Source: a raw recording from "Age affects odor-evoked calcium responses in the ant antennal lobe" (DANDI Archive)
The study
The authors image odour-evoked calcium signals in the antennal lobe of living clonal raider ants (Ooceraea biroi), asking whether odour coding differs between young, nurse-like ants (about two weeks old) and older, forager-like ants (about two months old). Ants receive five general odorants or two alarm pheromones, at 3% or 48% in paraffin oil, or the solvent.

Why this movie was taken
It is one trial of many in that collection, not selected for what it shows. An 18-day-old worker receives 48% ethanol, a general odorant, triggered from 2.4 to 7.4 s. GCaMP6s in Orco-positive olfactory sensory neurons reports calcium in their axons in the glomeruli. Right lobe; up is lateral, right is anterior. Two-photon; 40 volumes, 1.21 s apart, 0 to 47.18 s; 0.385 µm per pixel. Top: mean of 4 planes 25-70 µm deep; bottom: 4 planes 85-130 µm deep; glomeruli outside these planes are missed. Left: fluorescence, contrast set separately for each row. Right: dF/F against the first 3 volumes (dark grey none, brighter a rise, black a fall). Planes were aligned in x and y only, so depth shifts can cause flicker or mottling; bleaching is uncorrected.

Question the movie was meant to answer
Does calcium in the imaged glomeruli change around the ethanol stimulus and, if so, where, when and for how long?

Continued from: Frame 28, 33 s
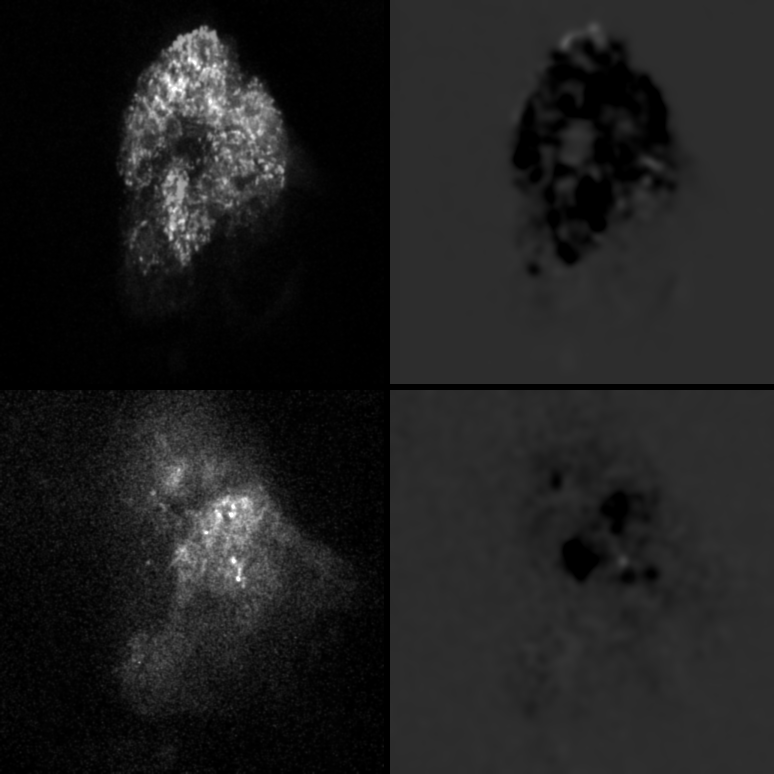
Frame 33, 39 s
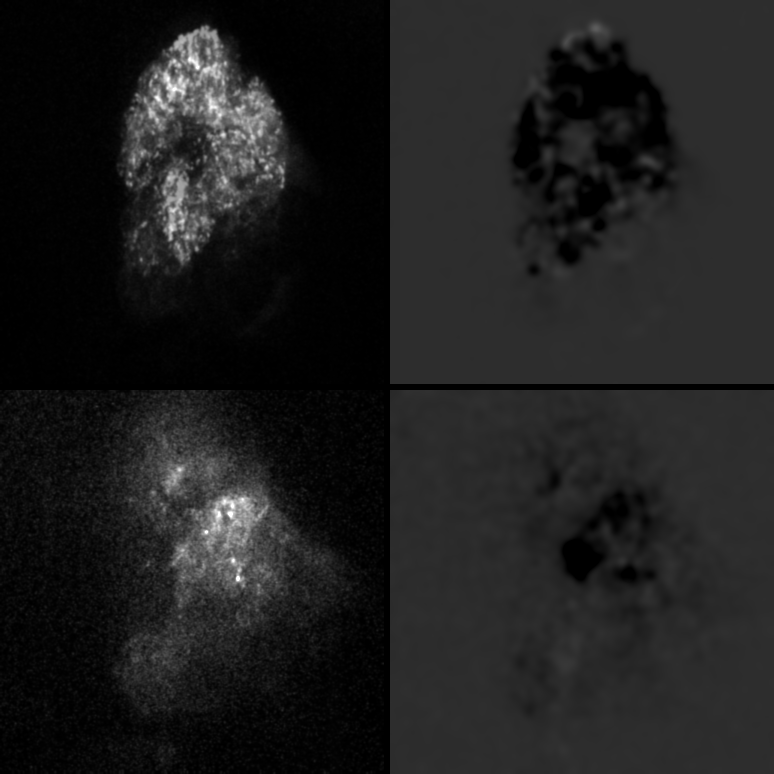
The brain completes another back-and-forth excursion, and by 39 s, nearly 32 s after odour offset, the sensory axons still show no ethanol response. The deep lateral cluster goes from loss at 33 s to a faint rise at 35 s, reads as a loss again at 36-38 s, then partly recovers. As it dims, small rises appear among the medial terminals of the shallow lobe and the strand outside the lobe strengthens; by 39 s those rises have mostly given way to losses. Terminals at the two depths changing in opposite directions, then reversing together, fit tissue crossing the planes better than calcium entering one receptor type's axons.

The lateral tip follows the same excursion: its rise of nearly 20% at 35 s shrinks to about 5% at 38 s and returns by 39 s. It therefore still tracks placement, with more axon-rich tissue probably entering the planes there between excursions; sustained calcium is possible but unsupported. The deep posterior loss also persists, consistent with drift and bleaching.

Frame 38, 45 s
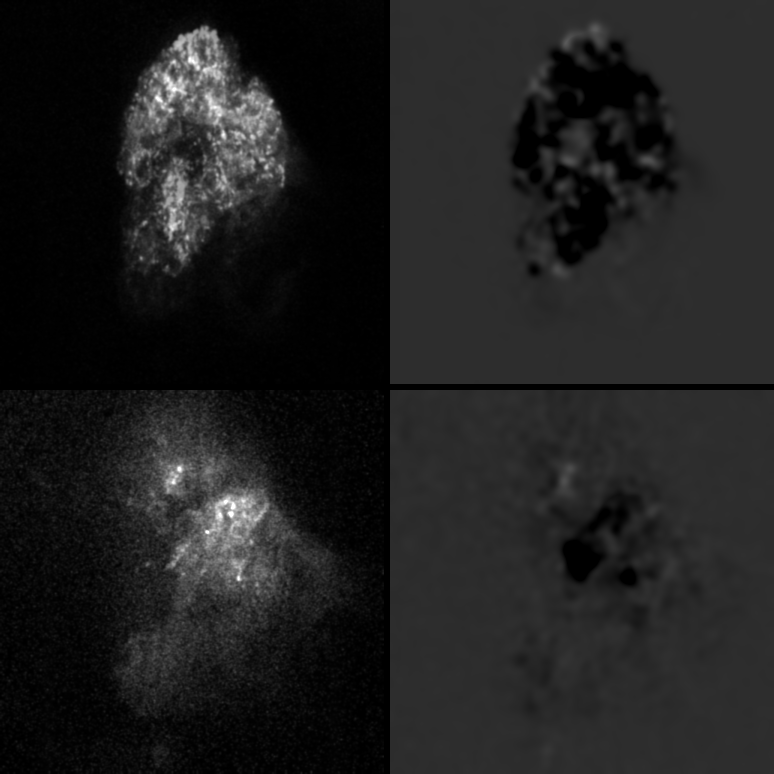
The brain makes one more excursion and returns. By 45 s, nearly 38 s after odour offset, the imaged axons still show no convincing ethanol response. The deep lateral cluster climbs from a loss at 39 s to a rise at 41 s, drops to a strong loss within one volume, then recovers to a rise at 45 s. GCaMP6s could brighten this quickly but should not fall so abruptly, so terminals leaving and re-entering the planes explain the cycle better than calcium bursts.

Medial terminals of the shallow lobe lose signal by 41 s, stay low at 42 s while the deep cluster also falls, partly recover at 44 s and are lost again at 45 s. The opposition between depths that I stressed at 39 s is therefore not fixed; the tissue probably tilts as well as shifting.

The deep posterior loss persists, consistent with drift and bleaching. A weak response, or one in unimaged glomeruli, could still have been missed.

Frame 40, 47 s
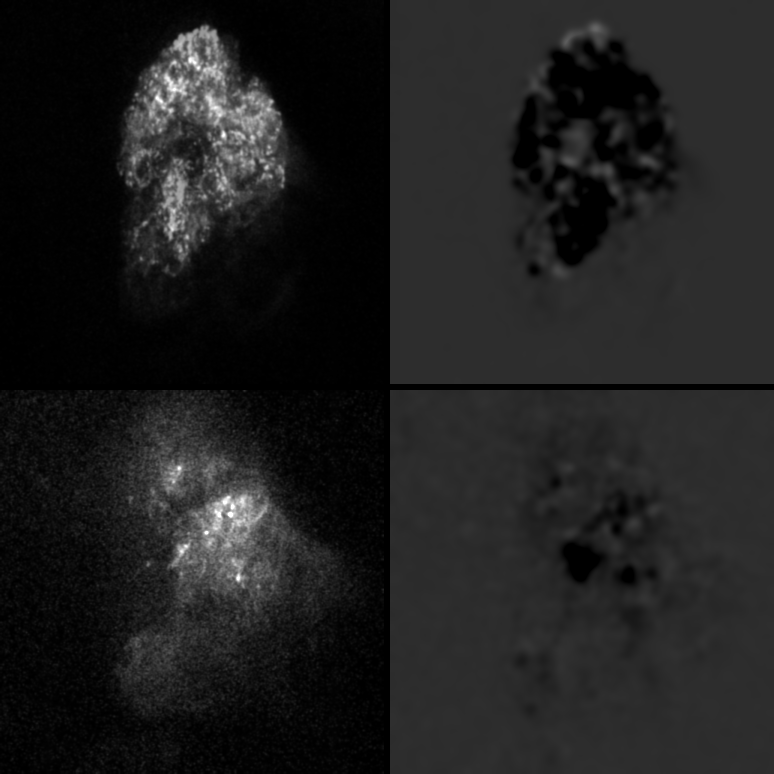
The recording ends with the antennal lobe still moving slightly and no convincing ethanol response, nearly 40 s after odour offset. The shallow lobe holds nearly the same pattern of rises and losses from 45 to 47 s, while the deep lateral cluster slips from a rise to near baseline and then to a slight loss. The deep posteromedial neuropil regains its rounded outline by 47 s, so the deeper tissue probably shifts or tilts more than the shallow tissue.

A short streak of terminals brightens at the posterior edge of the deep cluster, within the lasting loss. That loss eases from roughly 40% to 20-25% below baseline at its centre, and terminals reappearing there favour displacement over lasting inhibition as part of its cause, with bleaching possibly adding to it.

Across the trial, the two faint shallow patches at about 4-7 s almost disappear once similar placements are compared, and the one anterior to the core returned repeatedly without odour. A faint anterior rise from about 7 to 15 s was plausibly timed but never decayed cleanly and stayed far weaker than the rise at about the same site when this ant received ethylpyrazine. Movement leaves it unresolved, so this trial cannot show that ethanol activates no receptor type.

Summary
Orco-positive olfactory sensory neurons carry antennal input into the lobe. When receptors open, spikes drive calcium into their axon terminals, where GCaMP6s reports it. In other insects, neurons sharing a receptor usually converge on one glomerulus, so ethanol should raise glomerulus-sized patches.

Before the odour, terminals held baseline fluorescence with mixed fluctuations. During the stimulus, two faint rises persisted in the shallow lobe: one anterior to the core (4-7 s) and a rounded medial one (5-7 s, strongest at 6 s). Just after offset, at 8 s, the brain jumped back near its 0 s placement, and the anteromedial edge brightened until 11 s; a faint anterior rise lasted to about 15 s. From then on, displacement dominated: the brain held one position from 18 to 22 s, jumped at 23 s, returned at 24 s and repeated similar excursions to about 45 s. Glomerular rims, the deep lateral cluster and medial terminals changed abruptly with these steps, though not always together. The shallow lobe dimmed by about a fifth and the deep terminals by about a seventh, while one deep posterior loss persisted, probably reflecting drift and bleaching rather than inhibition.

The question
The movie answers this only partly. It shows no strong, widespread or long-lasting calcium rise in the imaged glomeruli that can be assigned to ethanol. The patches at 4-7 s shrink to within about 11% of baseline when similar placements are compared, close to their scatter before the odour, and the one anterior to the core returned at 11-15 s and 17-22 s with the tissue's placement. The anteromedial edge at 8-11 s was brighter than at the matching 0 s placement, but no more than it already varied before the odour.

The same ant's ethylpyrazine trial shows what a clear response looks like here: one anterior glomerulus rose from about 7 s, reached roughly 40% above the rest of the lobe by 13 s and stayed raised for more than 10 s despite movement. In the ethanol trial about the same site rose only 7-12%, from 7-8 s to 15 s, and did not decay cleanly afterwards. That is the best remaining candidate, and I cannot separate it from movement. No deep rise has convincing odour timing.

The volumes from 4 to 15 s matter most; the frames at 18, 33 and 47 s show changes long after odour offset. A weak, brief response, or one in unimaged glomeruli, remains possible, so this trial does not show that ethanol is ineffective.

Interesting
1. The brain moves in steps with pauses, with excursions at about 8-10, 16, 23, 27, 30, 36-38 and 42 s. Antennal, mouthpart or gut muscles might pull on it. I am confident of movement, not of its source. Simultaneous video of the ant, muscle recordings and solvent trials could identify the source and test whether ethanol alters it.

2. Several glomeruli show bright rims around dim centres, notably medial to the core. Orco-positive axons may occupy a shell, leaving the centre to other neurites; in hornets, sensory axons enter through the glomerulus's outer rim (PMC5469875). I am moderately sure of the rims, less so of this arrangement, because sectioning depth changes them. High-resolution stacks with synaptic and projection-neuron labels could test it.

3. Bright deep terminals adjoin a much fainter, rounded posteromedial neuropil. That neuropil might receive fewer labelled axons or contain Orco-negative input. The contrast is clear, but depth, scattering and sensor expression could contribute, so the interpretation is tentative. Orco antibody staining with a general neuropil label in cleared brains would separate these explanations.

